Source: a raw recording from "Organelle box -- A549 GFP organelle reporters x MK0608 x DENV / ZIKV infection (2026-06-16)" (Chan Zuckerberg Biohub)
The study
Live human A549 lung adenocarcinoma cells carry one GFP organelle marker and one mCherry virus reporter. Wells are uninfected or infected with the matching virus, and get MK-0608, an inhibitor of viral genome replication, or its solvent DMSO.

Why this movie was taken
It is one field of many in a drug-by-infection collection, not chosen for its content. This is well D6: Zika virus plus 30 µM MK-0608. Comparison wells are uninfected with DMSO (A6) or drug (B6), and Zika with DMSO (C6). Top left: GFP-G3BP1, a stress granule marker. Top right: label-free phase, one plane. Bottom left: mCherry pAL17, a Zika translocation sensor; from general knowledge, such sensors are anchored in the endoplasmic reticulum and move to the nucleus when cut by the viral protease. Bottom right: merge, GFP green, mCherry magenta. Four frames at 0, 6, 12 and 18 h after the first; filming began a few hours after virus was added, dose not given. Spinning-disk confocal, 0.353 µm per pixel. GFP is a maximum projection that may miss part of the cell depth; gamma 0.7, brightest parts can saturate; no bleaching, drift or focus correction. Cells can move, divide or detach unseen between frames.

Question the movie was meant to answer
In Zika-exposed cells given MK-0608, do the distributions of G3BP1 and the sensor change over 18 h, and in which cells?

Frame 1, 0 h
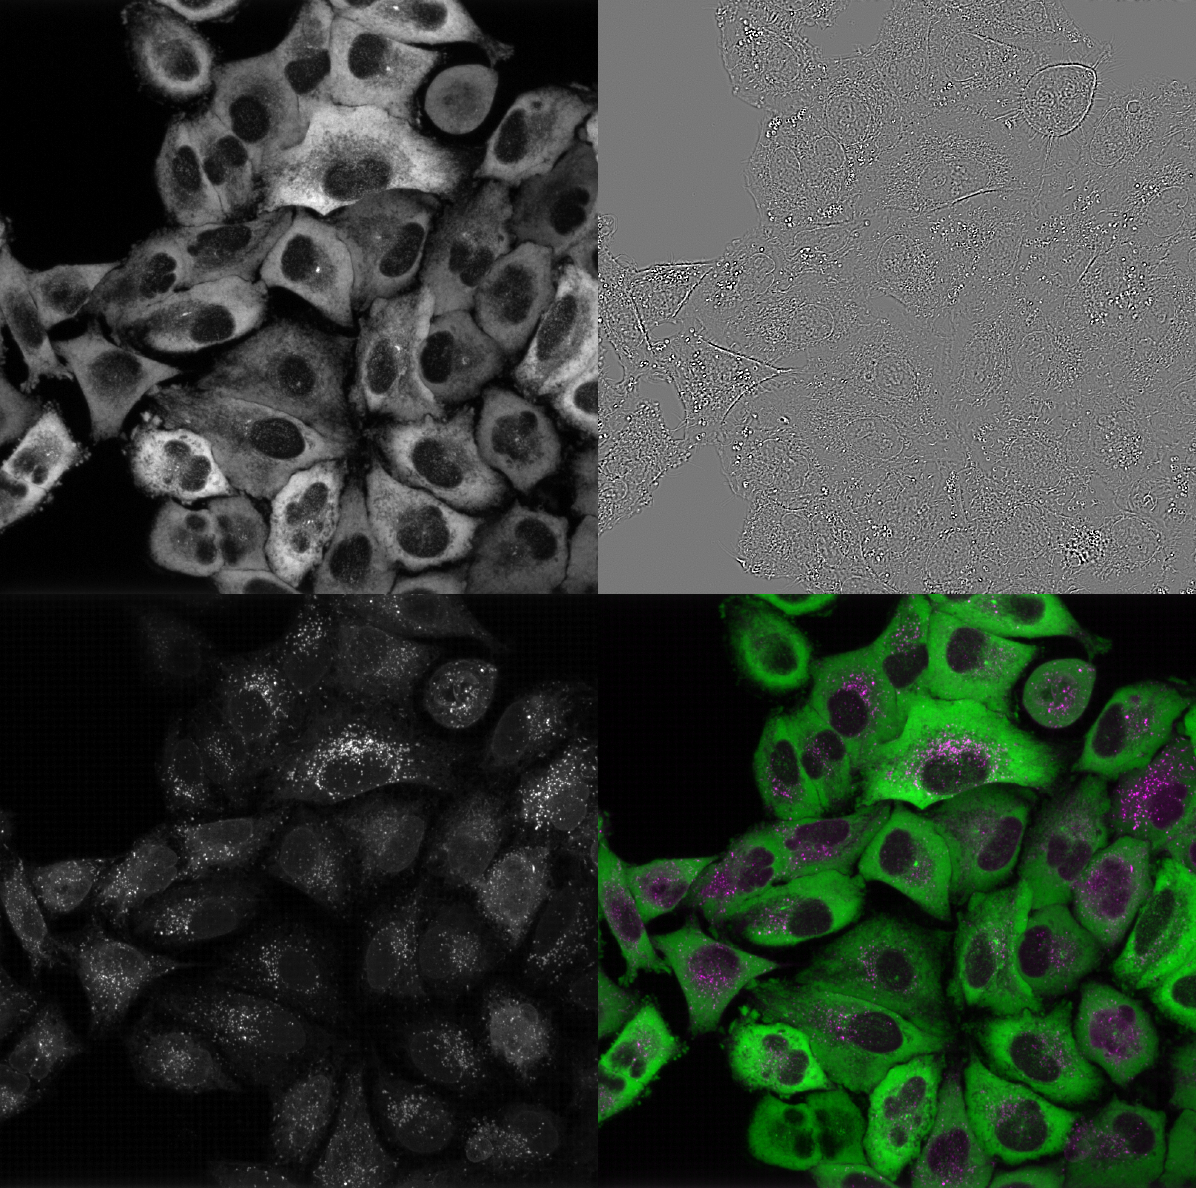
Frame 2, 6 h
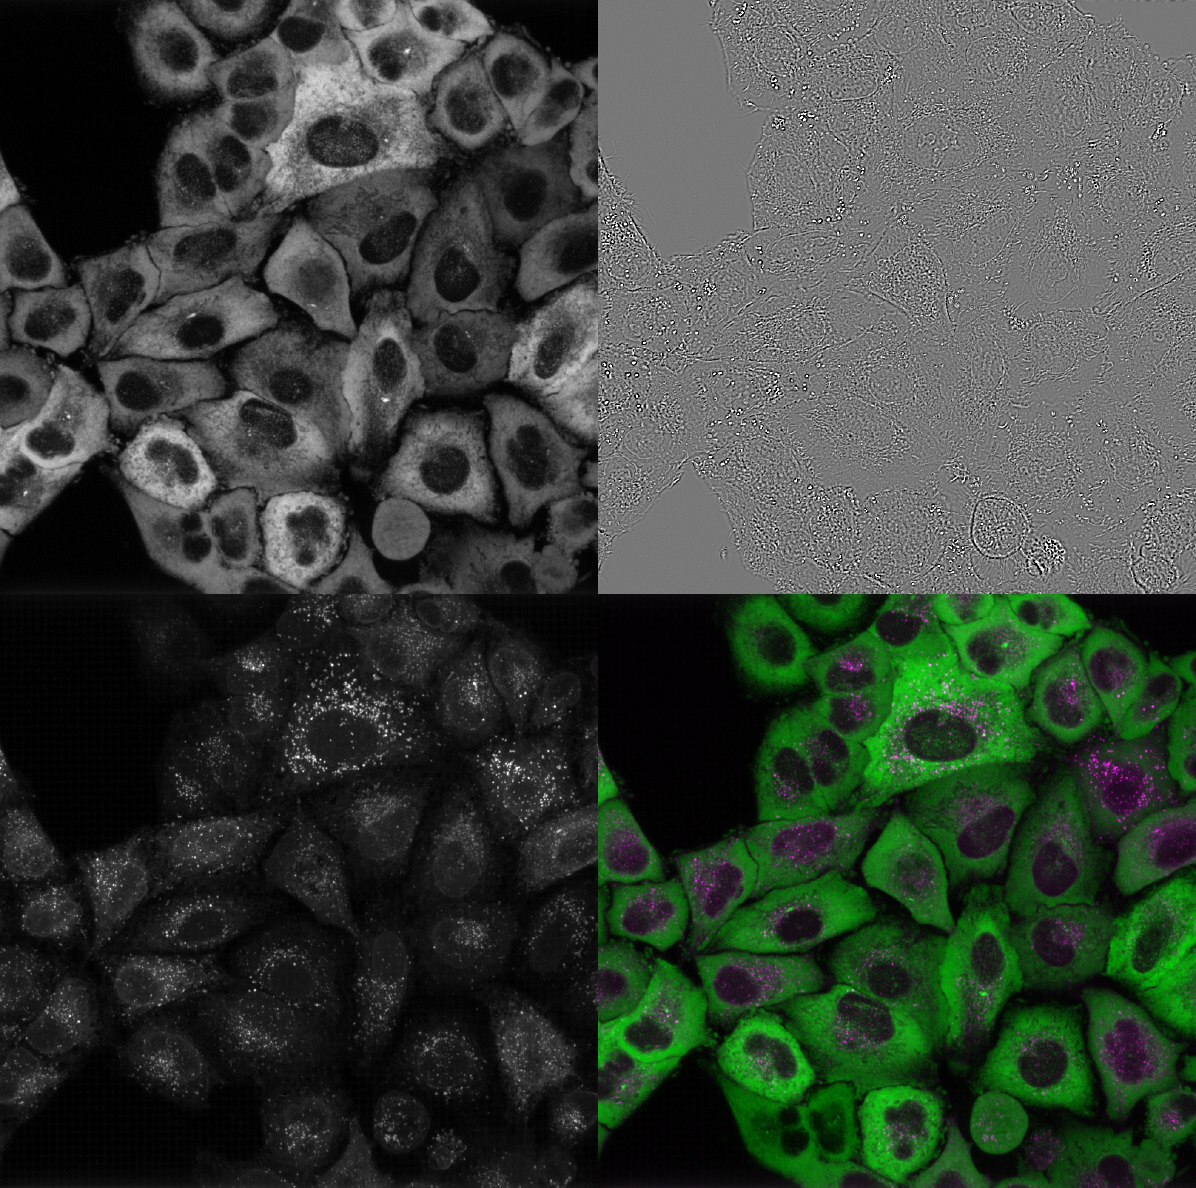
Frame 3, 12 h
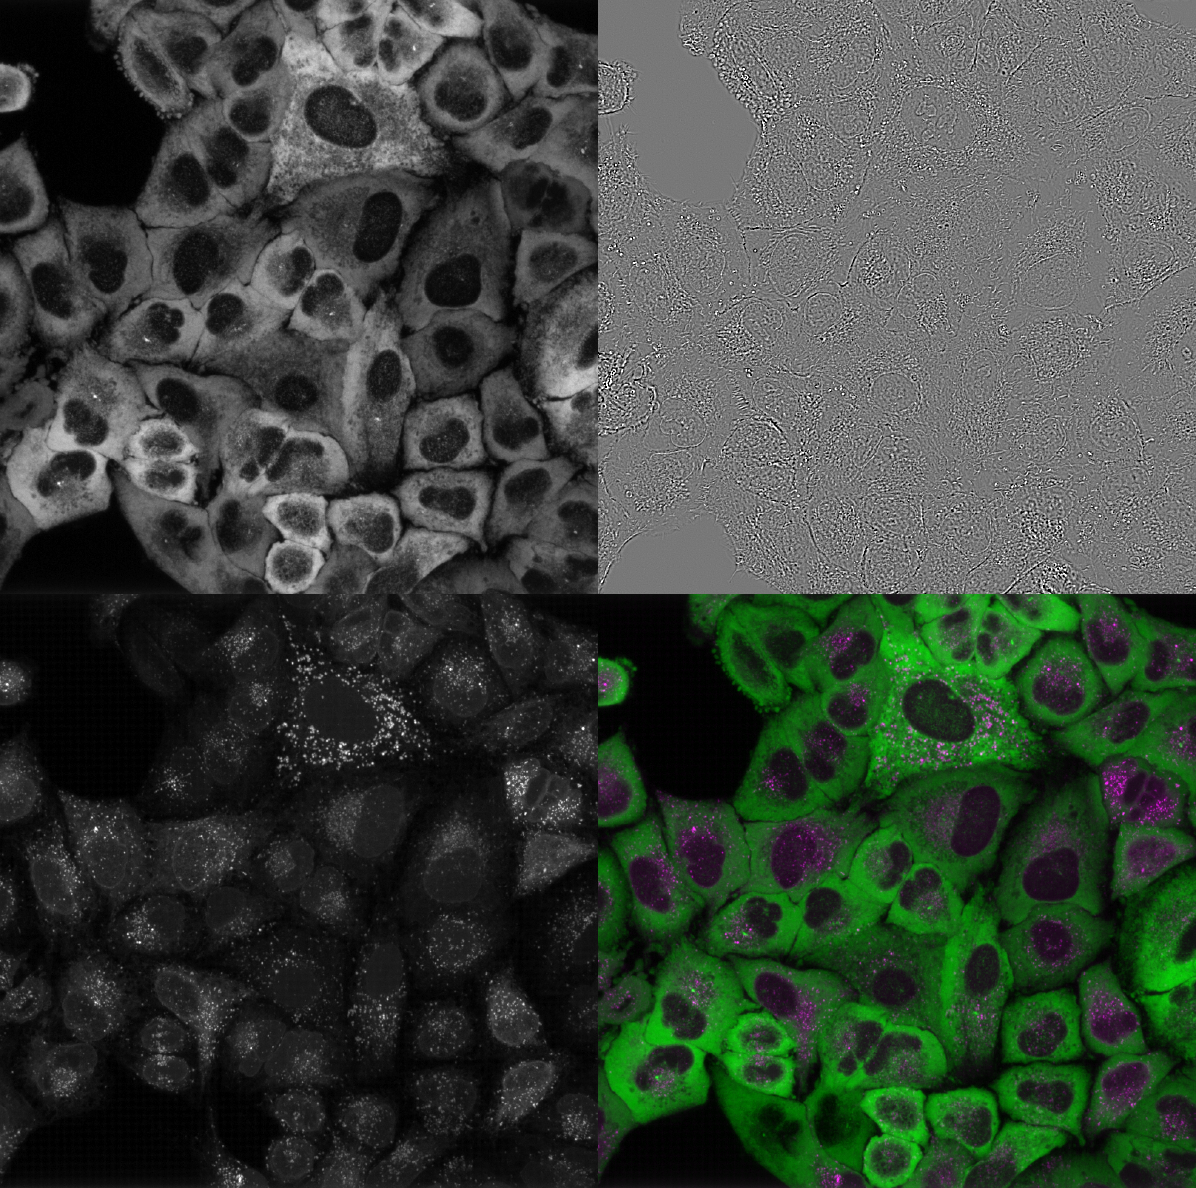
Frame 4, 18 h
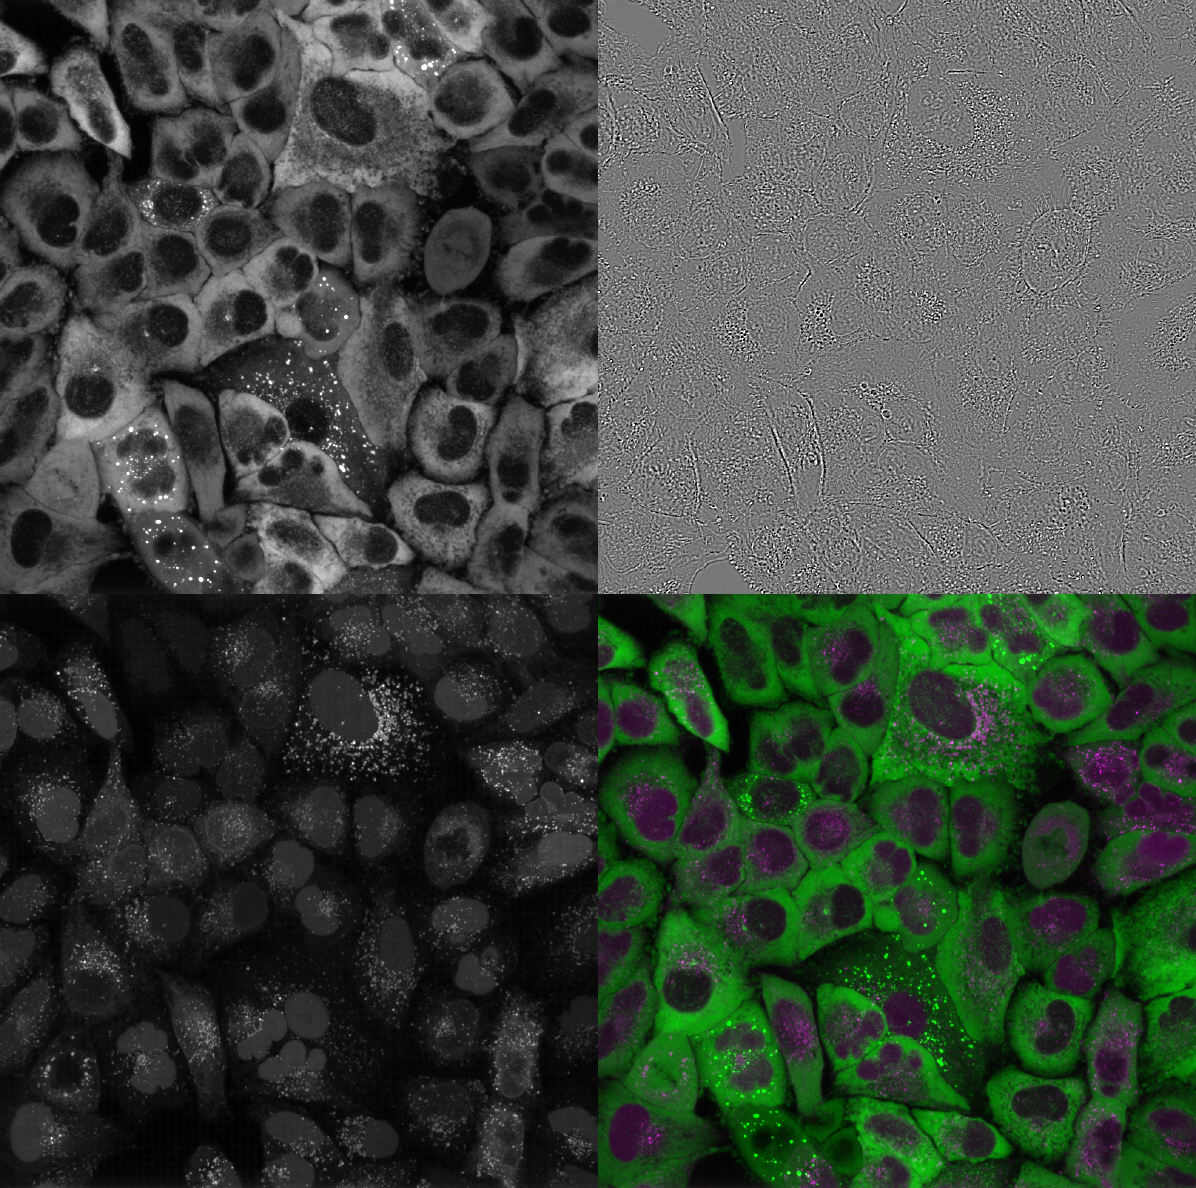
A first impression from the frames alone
Sensor breakthrough under MK-0608 is late and looks split between filled and unfilled neighbours. No nucleus clearly fills by 12 h, yet at 18 h roughly half hold even sensor signal, many without their earlier rim and network, while adjacent cells stay dark. Nuclear sensor should report NS2B-NS3 cleavage, and MK-0608 should limit the viral RNA that encodes the protease. A delay that ends in a sharp cell-to-cell split is not what uniform partial inhibition would most simply give. Possible causes, all inference: unequal infection, unequal conversion of the nucleoside to its active triphosphate, dilution of drug or virus by division, or slow translation of incoming genomes reaching a cleavage threshold. Two adjoining filled cells near the edge opposite the former gap could be sisters with a shared fate.

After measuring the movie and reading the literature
Drug-treated Zika cells light up late, unevenly
In one well given Zika virus and the antiviral MK-0608, a sensor of the virus's protease filled roughly a third to a half of measured nuclei only at 18 hours, later than in one undrugged Zika field; the mix of filled and unfilled neighbours also occurs without drug, and whether it is a true two-way split could not be settled.

Zika's NS2B-NS3 protease is abundant only after the genome is copied. A sensor held on the endoplasmic reticulum and released by the protease should therefore mark replication onset in each cell; MK-0608 blocks copying. That is general knowledge. Here I see only sensor moving into nuclei, not the protease, viral RNA or drug.

Two limits come first. Each condition is one well, so a drug effect cannot be separated from a well effect. And my test for a two-way split is weak: with realistic spread among filled cells it would miss a real split more often than not.

Seen: in the main field 1/21, 0/28, 2/28 and 11/30 nuclei exceed the uninfected 97.5th percentile at 0, 6, 12 and 18 h; nucleus/rim agrees (14/30 at 18 h), and hand placement gives 28/50. Pooled over three fields of the well it is 26/90. 'Half' is thus the upper part of the range. A few nuclei may fill by 12 h, especially in D6_9, and the main field is then slightly above the uninfected drug field (p=0.015).

Uninfected fields stay flat (1/36 and 0/29 at 18 h). One uninfected giant cell is bright in its nucleus throughout. Projection could lay reticulum or puncta over nuclei; GFP is a maximum projection and the record does not say how mCherry was reduced. It cannot easily explain a time- and virus-dependent rise with even interiors (0.12 vs 0.25 spread), though D6_9 lacks that difference. Unseen movement between frames prevents tracking most cells.

Without drug, one field gives 0/23, 2/33, 17/28 and 19/25. The drug field at 18 h lies above vehicle 6 h and at or below vehicle 12 h, so the lag is at least about one interval and less than two.

The sharp split is unsettled. D6 favours one group on all measures, but power is low, and nucleus/rim favours two groups in the vehicle field. Either way, filled and unfilled neighbours also coexist without drug, so the mix is not shown to be caused by the drug. Spread comparisons conflict: larger with drug by hand (p=0.09), smaller automatically. Sister fate is unsupported (p=0.06).

The likeliest account is partial inhibition delaying an already uneven infection. The nearest paper finds EC50 1.3-20 uM and incomplete suppression at 22 uM in Vero, though antigen was nearly blocked at 11 uM. What remains new is live single-cell timing under this drug. Replicate wells, dose series, frequent imaging and viral RNA staining would decide cause and shape.

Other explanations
1. True two-state split in drug-treated cells: for, by-eye contrast, and two groups favoured in DMSO on nucleus/rim; against, one group favoured in D6 on every measure, with weak power. Cannot be excluded. As a split caused by the drug (unequal triphosphate, all-or-none escape): about 10%; no measurement specifically favours it.
2. Unequal infection (unfilled cells uninfected or late): for, 6/25 C6_11 nuclei still below threshold at 18 h, and known heterogeneity in viral RNA; untested without stain. About 60% as a contributor, compatible with the best explanation.
3. Less effective virus, or density or other well difference, rather than drug: one well per arm, not excluded; about 20%.
4. Translation of incoming genomes only: should be early, but signal follows the vehicle wave; about 5%.
5. Division diluting drug or virus, resistant virus, sister fate: not testable at 6 h; under 5% as main cause.
6. Projection, leak, bleaching, focus or expression: uninfected fields stay flat and the filled nuclei are even, so not the rise; varied expression and ER or puncta over nuclei do blur the ratio.

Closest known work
Nearest: PMC4862633 (opened by passages): same drug and virus; dose-dependent inhibition in Vero, incomplete at 22 uM, viral RNA onset 10-12 h. Differs: bulk RNA and endpoint antigen, no live single-cell protease readout.
PMC9640912 (opened by passages): same kind of sensor; dengue reporter enters nuclei from about 8 h, half-maximum about 14 h on average (n=23 cells), linear rise, none in mock. Differs: dengue, U2OS; no polymerase-inhibitor experiment in the passages read.
PMC5826272 (opened by passages): extreme variation in dengue and Zika RNA between Huh7 cells. Differs: sequencing, no drug or sensor in passages read.
PMC10627821 (abstract only): heterogeneity in replication of another virus.
Left as new: only the combination, live single-cell timing of Zika sensor entry under this drug, in one well.

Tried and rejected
A check returned nothing. The first segmentation counted gaps as nuclei; replaced by stricter filters and hand-placed points. Automatic segmentation misses many lobed nuclei and keeps a few gaps, so its fractions may be biased either way; hand ratios use a crude cytoplasm zone and were placed unblinded. My earlier claim that a split would be detected in 87% of draws is withdrawn as general: it assumed a tight filled group. My earlier 'about 6 h' lag is narrowed to a bound. A a check count of nuclei 'between uninfected max and 1.9' is meaningless because that max is 2.10; by that strict maximum only 13/50 main nuclei exceed uninfected. The giant cell reads -0.2 or -0.3 at 12 h and 1.4-1.7 at 18 h depending on method. Nuclei of one field are not independent replicates, so p values describe these fields only. Literature searches found no single-cell study of this drug with such a sensor; weak evidence of absence.

